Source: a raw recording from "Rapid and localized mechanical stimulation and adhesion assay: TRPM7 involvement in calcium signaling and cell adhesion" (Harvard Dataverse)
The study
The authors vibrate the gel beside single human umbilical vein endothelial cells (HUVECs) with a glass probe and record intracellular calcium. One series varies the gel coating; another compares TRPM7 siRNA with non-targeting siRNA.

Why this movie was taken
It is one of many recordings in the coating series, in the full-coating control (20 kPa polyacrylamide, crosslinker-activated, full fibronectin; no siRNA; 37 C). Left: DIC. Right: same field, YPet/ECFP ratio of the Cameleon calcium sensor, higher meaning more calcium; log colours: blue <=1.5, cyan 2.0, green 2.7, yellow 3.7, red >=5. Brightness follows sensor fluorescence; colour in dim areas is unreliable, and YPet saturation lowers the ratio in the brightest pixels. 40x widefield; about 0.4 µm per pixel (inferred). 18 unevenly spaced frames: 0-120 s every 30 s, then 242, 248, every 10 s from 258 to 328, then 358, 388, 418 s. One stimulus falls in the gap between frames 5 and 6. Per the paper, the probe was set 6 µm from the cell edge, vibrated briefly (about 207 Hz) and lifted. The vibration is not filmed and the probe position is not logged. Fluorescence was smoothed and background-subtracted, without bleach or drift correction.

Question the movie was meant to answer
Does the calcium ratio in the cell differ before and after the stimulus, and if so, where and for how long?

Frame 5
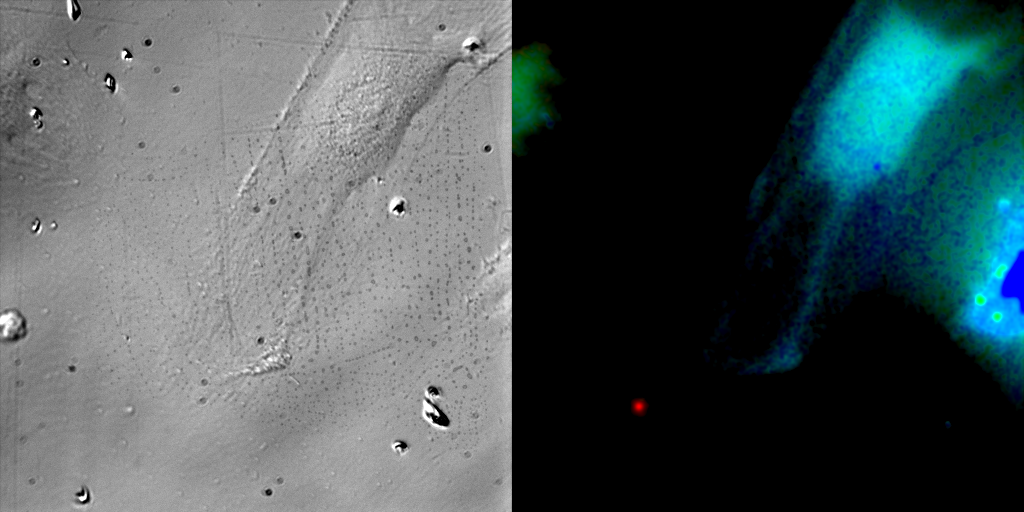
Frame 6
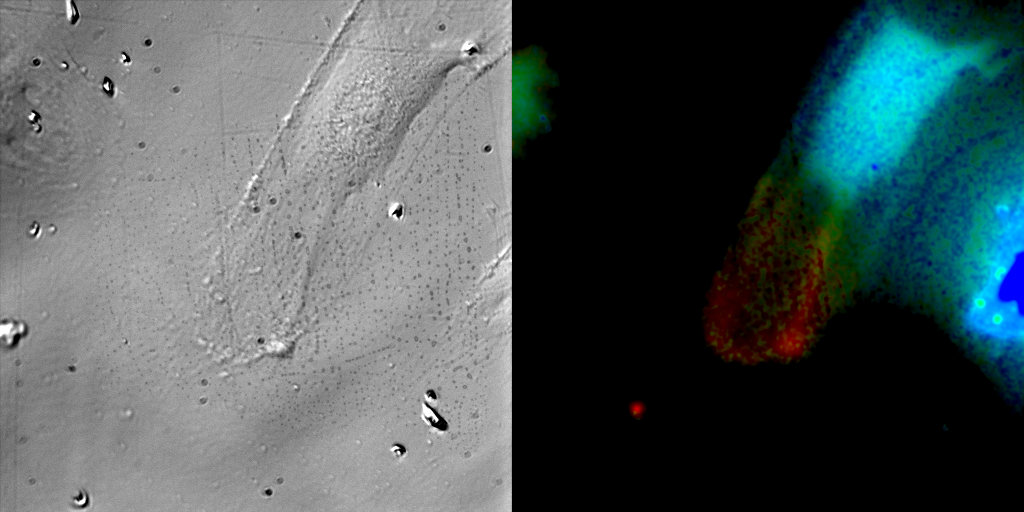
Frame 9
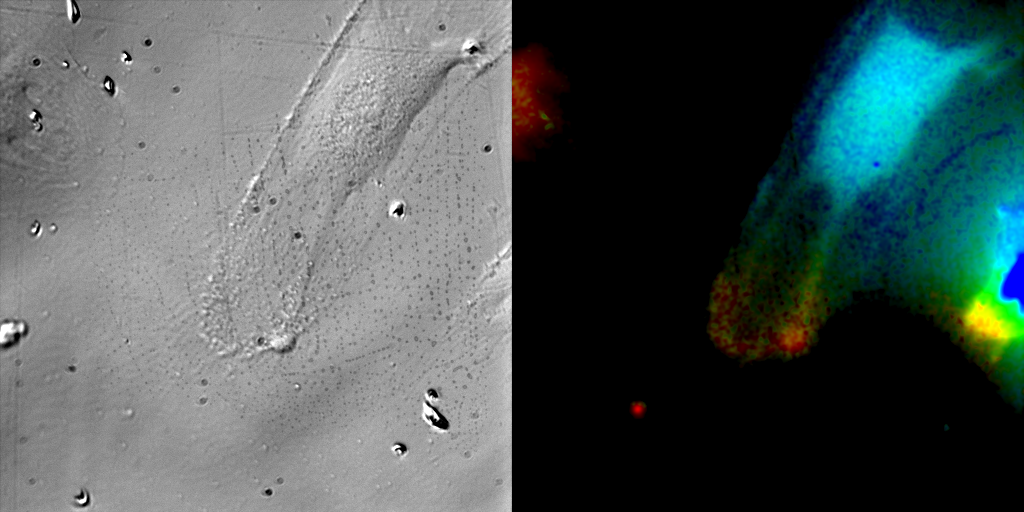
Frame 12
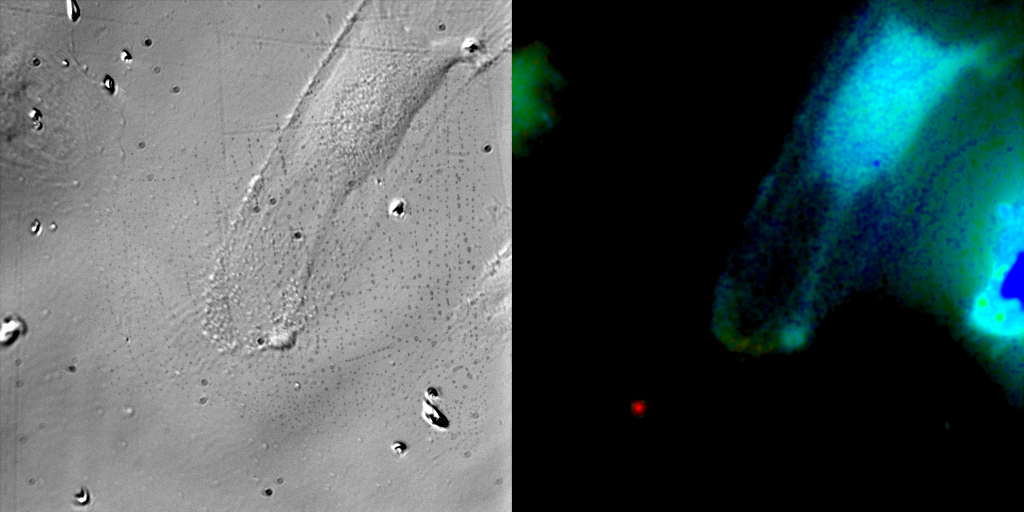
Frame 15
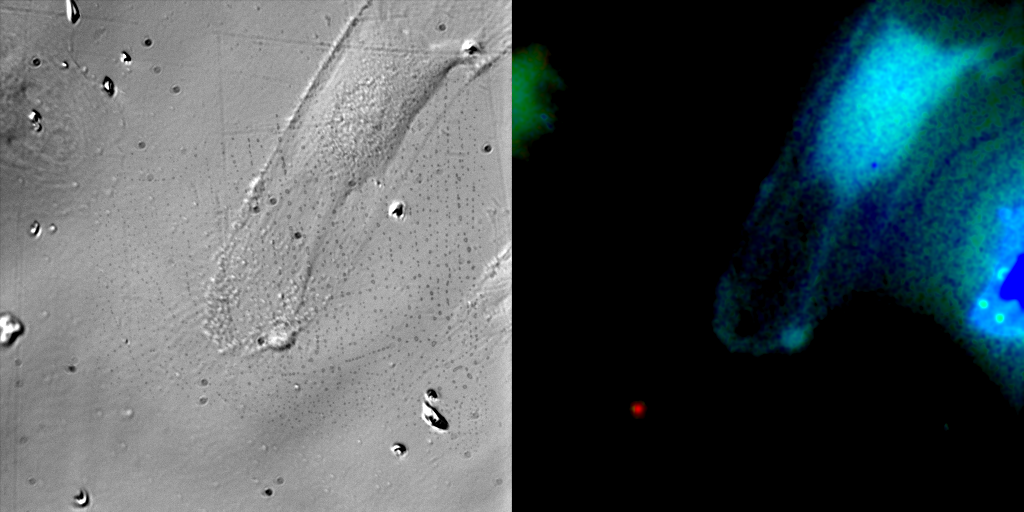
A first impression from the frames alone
Two neighbours respond to a late signal that the target's own body seems to ignore. Seen: by schedule the bright neighbour's rim begins to rise at 258 s. Both neighbours are high at 268-278 s, on different sides of the target, while the target body is already near 2 and stays there. Known: stressed endothelial cells can release ATP, and P2 receptors then release store calcium. Inference: if a diffusible signal left the distal sheet, the target body should have met it too. Its silence could mean autocrine receptor desensitisation, drained or IP3-insensitive stores, poor receptor expression, or a signal that did not come from the target. The upper body showed no visible rise, so refractoriness caused by its own calcium rise is not an easy explanation. The notes treat the neighbours' delay but not the body's silence.

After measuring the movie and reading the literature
Two cells answer late; stimulated cell's upper body doesn't
In one recording, two cells near a mechanically nudged blood-vessel cell showed a calcium rise 16 to 26 seconds after filming resumed, while the upper and middle body of the nudged cell showed none; where the late signal came from was not tested.

The tests that would decide this claim (P2 blockers, an ATP pulse, unstimulated recordings, a logged probe position) are absent from these files, and the one that could be run on the source came out neutral. What follows is one event in one cell.

A HUVEC vibrated near one end showed a strong calcium rise in its thin distal sheet. When imaging resumed the rise was still advancing: at 248 s the lower body reached 3.1 from 1.9, but the rise faded over about 40 um, lifting the mid body only to 2.1 and the upper body not at all, and then retreated.

Two other cells followed, 2 of 2 visible. The bright neighbour began at its lower free edge at 258 s and reached about 3.7 at 268-278 s; the dim cell on the opposite side went from about 2.5 to the top of the scale at 268-278 s. In those frames 0 of 64 blocks of the target's body rose by more than 0.05 in ln ratio, where the same measure had found 26 at 248 s. The silence is therefore real for the upper and mid body at 10 s sampling, but the first reader's wording is too wide: the lower body had fired 20 s earlier, and the distal sheet was still high.

If the signal came from the distal tip, the body (85-130 um) was about as near as the responders (88-132 um). The most economical reading is that this body released store calcium poorly from the start, giving both a wave that stayed local and no late answer. In the same laboratory's earlier study, most HUVEC responses were global and became mostly local when the ER was emptied or PLC blocked. The link is inference, and so is ATP.

Several measurements weaken it. Onset within the neighbour's lower rim shows no gradient from the target's tip (r = -0.03, 33 blocks), so the target as source is unsupported. That rim was also slightly raised at 0 s, before any stimulus, and at 418 s. In another cell of the same dish, the visible neighbour stayed at rest, while the target's far pole fired some 15 s after its near pole and the near pole rose again locally 25 s after its peak. So target cells can fire late and again, and the top of the present cell, off-field, may have done so. Of five movies opened, this one alone gave an informative neighbour: 0 of 1 repeats.

The paper reports the mostly local response and measures only near the probe; neighbours do not appear in the text searched. Delayed, partial, P2-dependent neighbour responses are known in osteoblasts and HUVEC refractoriness is known. What is left is a single uncontrolled case of a known kind.

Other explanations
1. The signal did not come from the target or did not reach its body: delayed mechanical effect, probe lift or flow, an unlabelled or off-field cell (about 25%). For: onset order in the neighbour does not point to the target tip; probe position unlogged; the neighbour is mostly off-field. Against: two cells on two sides within about 10 s, after the target's own response.
2. Refractoriness or receptor desensitisation after the target's recent activity (about 15%). For: the lower body had reached 3.14 only 20 s earlier; probed HUVECs did not respond again within 17 s, with a roughly 30 s refractory stage in the model (PMC3531288). Against: the upper body never rose, and in the same-dish cell C6 the near pole rose again locally 25 s after its peak. Desensitisation without a calcium rise is untested.
3. Spontaneous activity of the neighbours (about 10%). For: the bright neighbour's rim was slightly raised at 0 s and 418 s (+0.07, +0.11, against +0.69 in the event); five baseline frames at 30 s could miss brief events. Against: both cells rise together, once in 18 frames.
4. A body response hidden by saturation, haze or 10 s sampling (about 10%). Against: 26 of 64 equally bright blocks were detected at 248 s; both neighbours were high in two frames 10 s apart. A shorter transient in the body is not excluded.

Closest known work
Nearest opened: PMC6205812 (passages): one micropipetted osteoblast, delayed P2-dependent rises in a percentage of neighbours, scaling with ATP. Same: delayed neighbours, partial responders. Left as new: only the comparison with a resting part of the stimulated cell's own body, in HUVEC, once; the passages read do not address it.
PMC3203865 (opened, passages): same laboratory, sensor type, HUVEC and gel vibration; local versus global responses. Differs: global is the majority; ER depletion or PLC block makes them local; no passage on neighbouring cells found.
PMC3531288 (opened, passages): mechanically probed HUVEC chains, refractory cells. Differs: contacting cells, gap junctions taken as dominant.
PMC5640625 (opened, passages): astrocyte waves by gap junction near and extracellular ATP far, onto reporter cells 100-300 um away. Differs: cell type, contact.
PMC13738708 (opened, abstract only available): endothelial injury wave, ATP- and P2-dependent beyond the first ring. Differs: monolayer and vessel.
PMC4836367 (not opened, abstract seen): endothelial cells differ in agonist sensitivity. Differs: acetylcholine, intact arteries.

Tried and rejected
Saturation as the cause of the flat body: rejected by the 3.14 lower-body reading at equal brightness. Small body rise at frame 11 (block maximum 0.048): close to the pre-stimulus maximum of 0.032 and at the neighbour-facing edge, so not taken as a response. Green flank between target and neighbour: probably haze, little matching DIC structure. Locating the source from onset order: no gradient from the target tip. Neighbour's core: clipped at 1.50, unusable. Counting neighbours across movies: one informative neighbour in five. Corrected from my first draft: the times for C6, the fading distance (about 40 um, not 10), and the neighbours' duration (high in two frames 10 s apart).
Projection and display: there is no projection or averaging over time, but widefield haze, smoothing, per-frame background subtraction and hue decoding could hide changes under about 5%, and the 10 s spacing could hide a brief rise; they could not create the neighbours' rises.

